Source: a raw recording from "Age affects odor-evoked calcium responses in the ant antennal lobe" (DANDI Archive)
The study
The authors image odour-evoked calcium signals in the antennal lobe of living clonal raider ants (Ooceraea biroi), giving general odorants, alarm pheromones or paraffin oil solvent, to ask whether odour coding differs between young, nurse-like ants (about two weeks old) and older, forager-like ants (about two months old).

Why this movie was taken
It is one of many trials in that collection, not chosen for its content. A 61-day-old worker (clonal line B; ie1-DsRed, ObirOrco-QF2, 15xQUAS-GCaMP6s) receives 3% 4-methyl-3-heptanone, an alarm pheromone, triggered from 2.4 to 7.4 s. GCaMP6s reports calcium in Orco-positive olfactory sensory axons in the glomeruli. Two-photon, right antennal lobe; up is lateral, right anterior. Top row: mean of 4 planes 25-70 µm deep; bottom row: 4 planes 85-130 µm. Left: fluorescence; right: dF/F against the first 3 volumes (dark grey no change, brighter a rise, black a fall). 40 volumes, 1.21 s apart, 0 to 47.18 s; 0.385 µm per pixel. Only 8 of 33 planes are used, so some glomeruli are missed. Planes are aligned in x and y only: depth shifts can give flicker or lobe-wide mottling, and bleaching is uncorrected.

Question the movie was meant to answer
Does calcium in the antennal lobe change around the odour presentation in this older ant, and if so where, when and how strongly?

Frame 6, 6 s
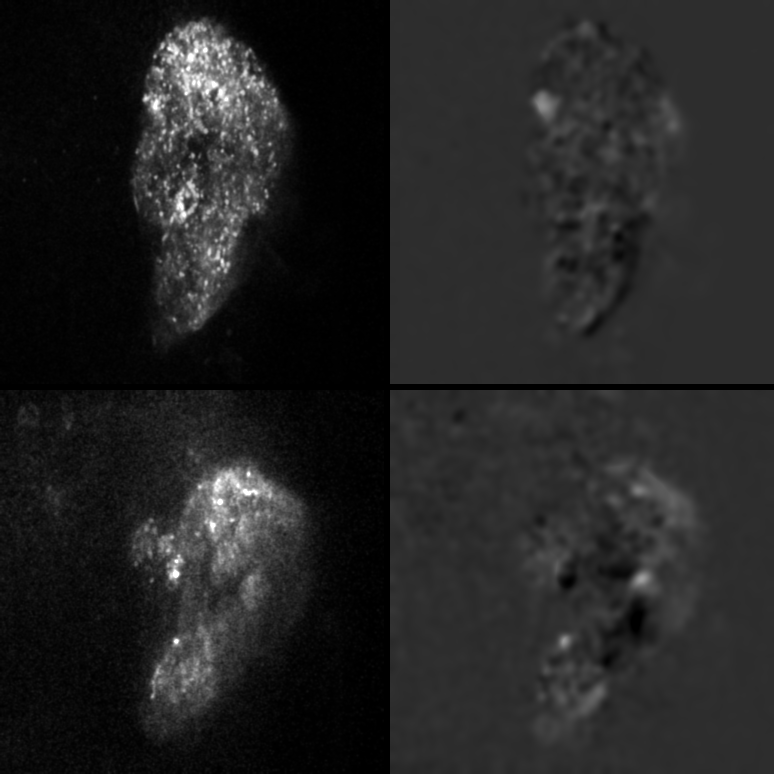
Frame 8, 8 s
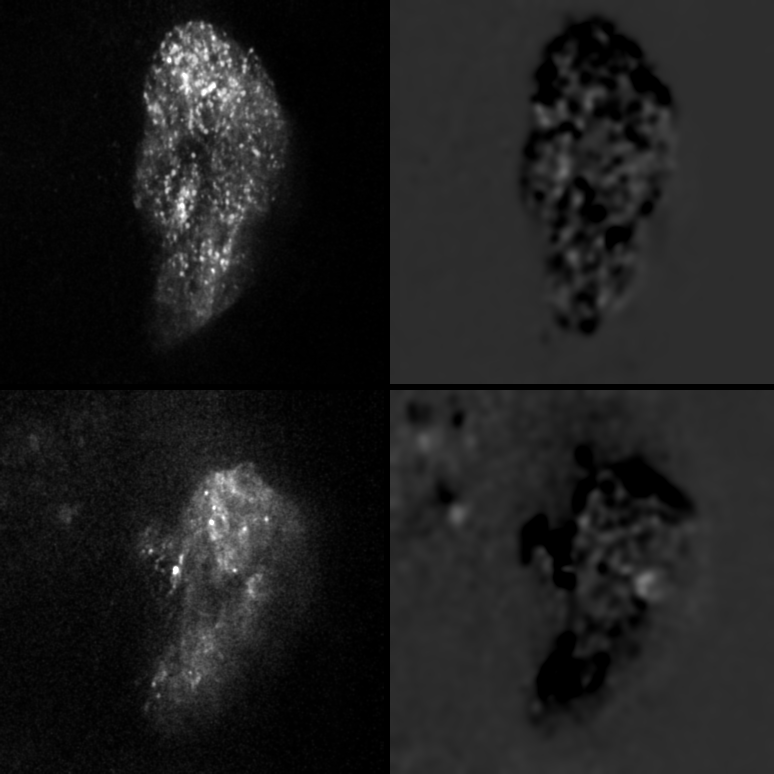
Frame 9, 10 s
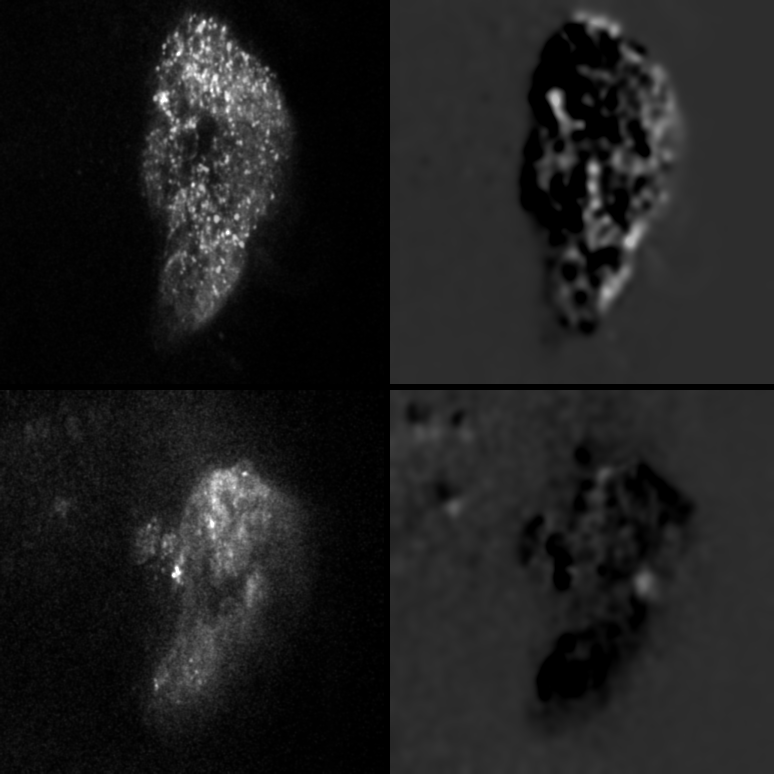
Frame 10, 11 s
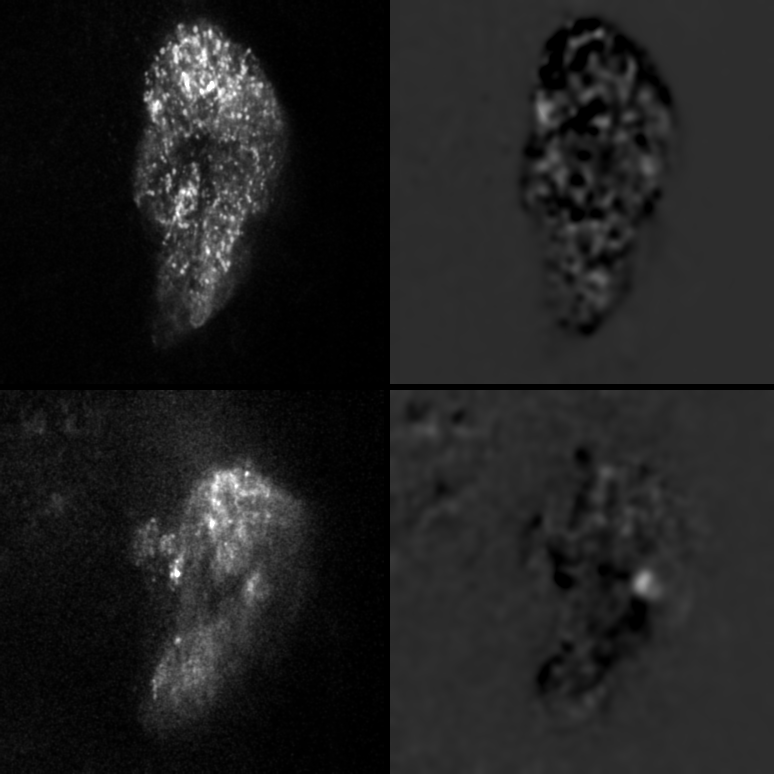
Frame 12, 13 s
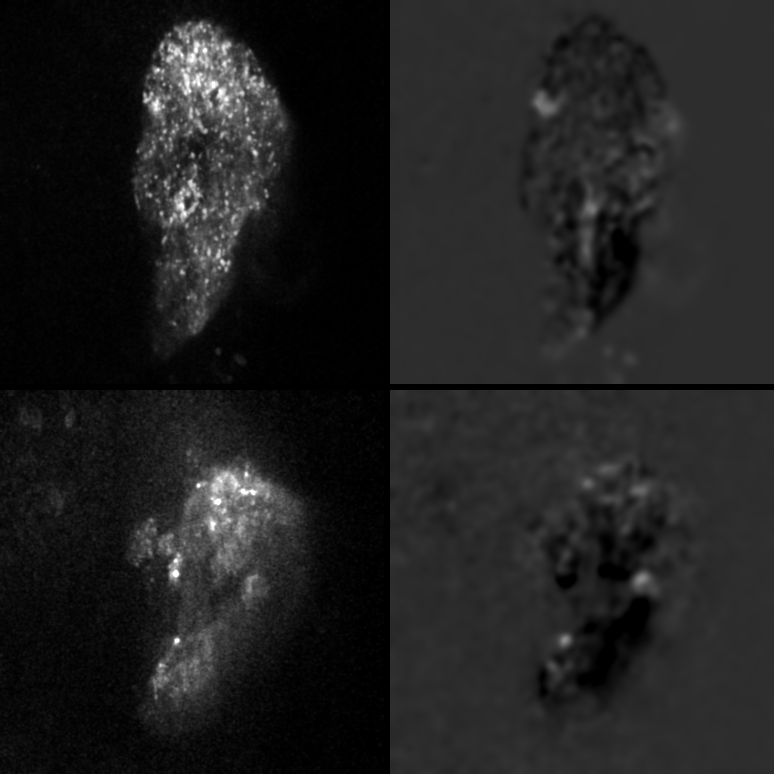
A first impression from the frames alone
One superficial glomerulus rises during the alarm pheromone and appears to stay raised for over 30 s after the odour command ends. Seen: the patch is near baseline at 4 s, rises at 5 s, peaks at 7 s (about +65% in the notes), and returns to the same place after each jerk, progressively weaker, until about 45 s. Neighbouring neuropil stays near baseline in the steadier volumes. Established: GCaMP6s decays over seconds at most, so indicator decay alone is a poor explanation. Inference: lingering pheromone, continued receptor firing or slow calcium removal in these axons. A sustained receptor input would suit a lasting alarm state, but that function is a guess. A lasting position offset may add to the late part; the notes report the same site in a second pheromone trial of this ant, which makes offset alone unlikely.

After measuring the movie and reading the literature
Alarm scent spot stays lit after the puff
In two of two alarm-scent recordings opened from one older ant, a tiny spot in the brain's smell centre brightened during a five-second puff and stayed bright for about 25 seconds or more afterwards; leftover scent could explain it, and two other ants did not show it in the layers viewed.

What could not be tested comes first: no solvent trial of this ant, no vapour or spike measurement, and only 8 of 33 planes, so full depth registration was impossible.

An older clonal raider ant was given the alarm pheromone 4-methyl-3-heptanone for five seconds while calcium was imaged in its smell-neuron axons. One small spot at the posterior edge of the lateral lobe is at baseline at 3.6 s, rises at 4.8 s and reaches +64% at 7.3 s. It averages about +36% from 12 to 29 s in steady volumes, with surrounding tissue slightly below baseline, and falls below half its maximum at about 33 s.

The lobe moves in depth. Against motion: no random site of 300 matched the spot up to 39 s; late volumes whose surroundings match baseline still show +40 to +53%, with local shape unchanged, r 0.97; and removing shared motion leaves a step about ten null standard deviations in size. For motion: shared components explain 54-62% of the spot's variance, and it drops with each jerk. Averaging four planes could mix some of this in, especially late.

The count is 2 of 2 opened heptanone trials in this ant, 0 of 2 other old ants, 0 of 1 propionic acid trial and 0 of 1 solvent trial. The repeat is weaker: its lobe shifts near odour onset, motion explains 67-84%, and at the independently mapped site the rise lasts (0.31, 0.38, 0.31) but does not return to baseline, still 0.24 at 40-45 s. The matching place in ant C could not be found, and missed planes could hide a response in either ant.

The title's "one glomerulus" is true only of the superficial planes. A deep site in the same trial also stays at about +62% to 19 s, then +34% and +16%. Two sites with long tails favour a shared cause. Leftover pheromone in the delivery system, mount or sensilla is therefore the simplest reading, since fly sensory axon calcium stays up while odour persists. Prolonged firing or slow calcium removal remains possible. GCaMP6s decay is too quick (established). A role in lasting alarm is a guess.

The nearest paper is the source. It probably plots such tails at 48%, and its area measure covers frames 6-40; the passages read do not discuss pheromone response duration. Prolonged post-odour calcium is known in fly sensory axons and ant projection neurons, on shorter scales. What is left as new is one measured case in one ant, with an ordinary explanation more likely than not.

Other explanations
1. Prolonged receptor firing or slow calcium removal after the vapour has gone: about 27%. For: a nearly flat plateau. Against: nothing separates it from lingering odour, and the deep site suggests a shared cause. 
2. Lasting depth offset or bleaching producing the late part: about 10%. For: motion alone explains 54-62% of variance in the main movie and 67-84% in the repeat; the repeat shifts at odour onset; its mapped site does not return to baseline; among its best depth-matched plateau against baseline pairs the excess ranges from 0.10 to 0.57, and for plateau against late pairs from 0.07 to 0.46. Against: depth-matched volumes and unchanged local shape in the main movie, and a step coefficient about ten null sd. 
3. Indicator decay alone: under 2% (established GCaMP6s kinetics). 
4. Air-flow or touch response: a few percent; propionic acid through the same delivery gives no rise there, but no solvent trial of this ant was available.

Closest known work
Nearest: PMC11265976 (opened), the source: same preparation, ants and odour; probably plots the tail at 48%, does not discuss it in the passages read. Left as new: a 3% trial measured at one site with a plateau of about 25 s after the command, in one ant. 
PMC5960692 (opened by passages): fly sensory axons, 10 s odour checked with a vapour detector; prolonged post-odour responses are a category, most positive responses reach baseline within a 20 s recording. 
PMC6581506 (opened by passages): fly sensory axon calcium stays sustained during 2 min stimulation; during, not after, the odour. 
PMC2841603 (opened by passages): Camponotus projection neurons; slow return over several seconds and some prolonged tonic components after 1 s odours; second-order cells, general odorants. 
PMC6038709 (abstract opening only): CALX exchanger in fly sensory neurons, a candidate mechanism. 
Hart et al. 2023, the paper's reference 18: tried as PMC10334690 (id from memory), not in the open collection; it may show the same tail.

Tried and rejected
Bleaching as cause: ring and lobe fall by 5-10% while the patch is raised. A brief 4.8-12 s response plus motion fits worse than a sustained one in the main movie (R2 0.58-0.66 against 0.77-0.85). Steady fading from the peak: replaced by a plateau and then a fall in the main movie; the fall in the repeat depends on disc placement. Only one lasting site: rejected, a deep site also outlasts the odour. Site-matched test in ant C: failed, mapped point outside the lobe. Averaging or projection as source: averaging four planes can dilute a small glomerulus and can mix depth shifts into the signal, and the dF/F panel is divided by only 3 baseline volumes; the rise survives in the fluorescence panel with depth matching, but not a full depth registration. Lasting dark spots beside the mapped site with propionic acid could be suppression, but the lobe drifts, so not claimed. An alarm function is untested.

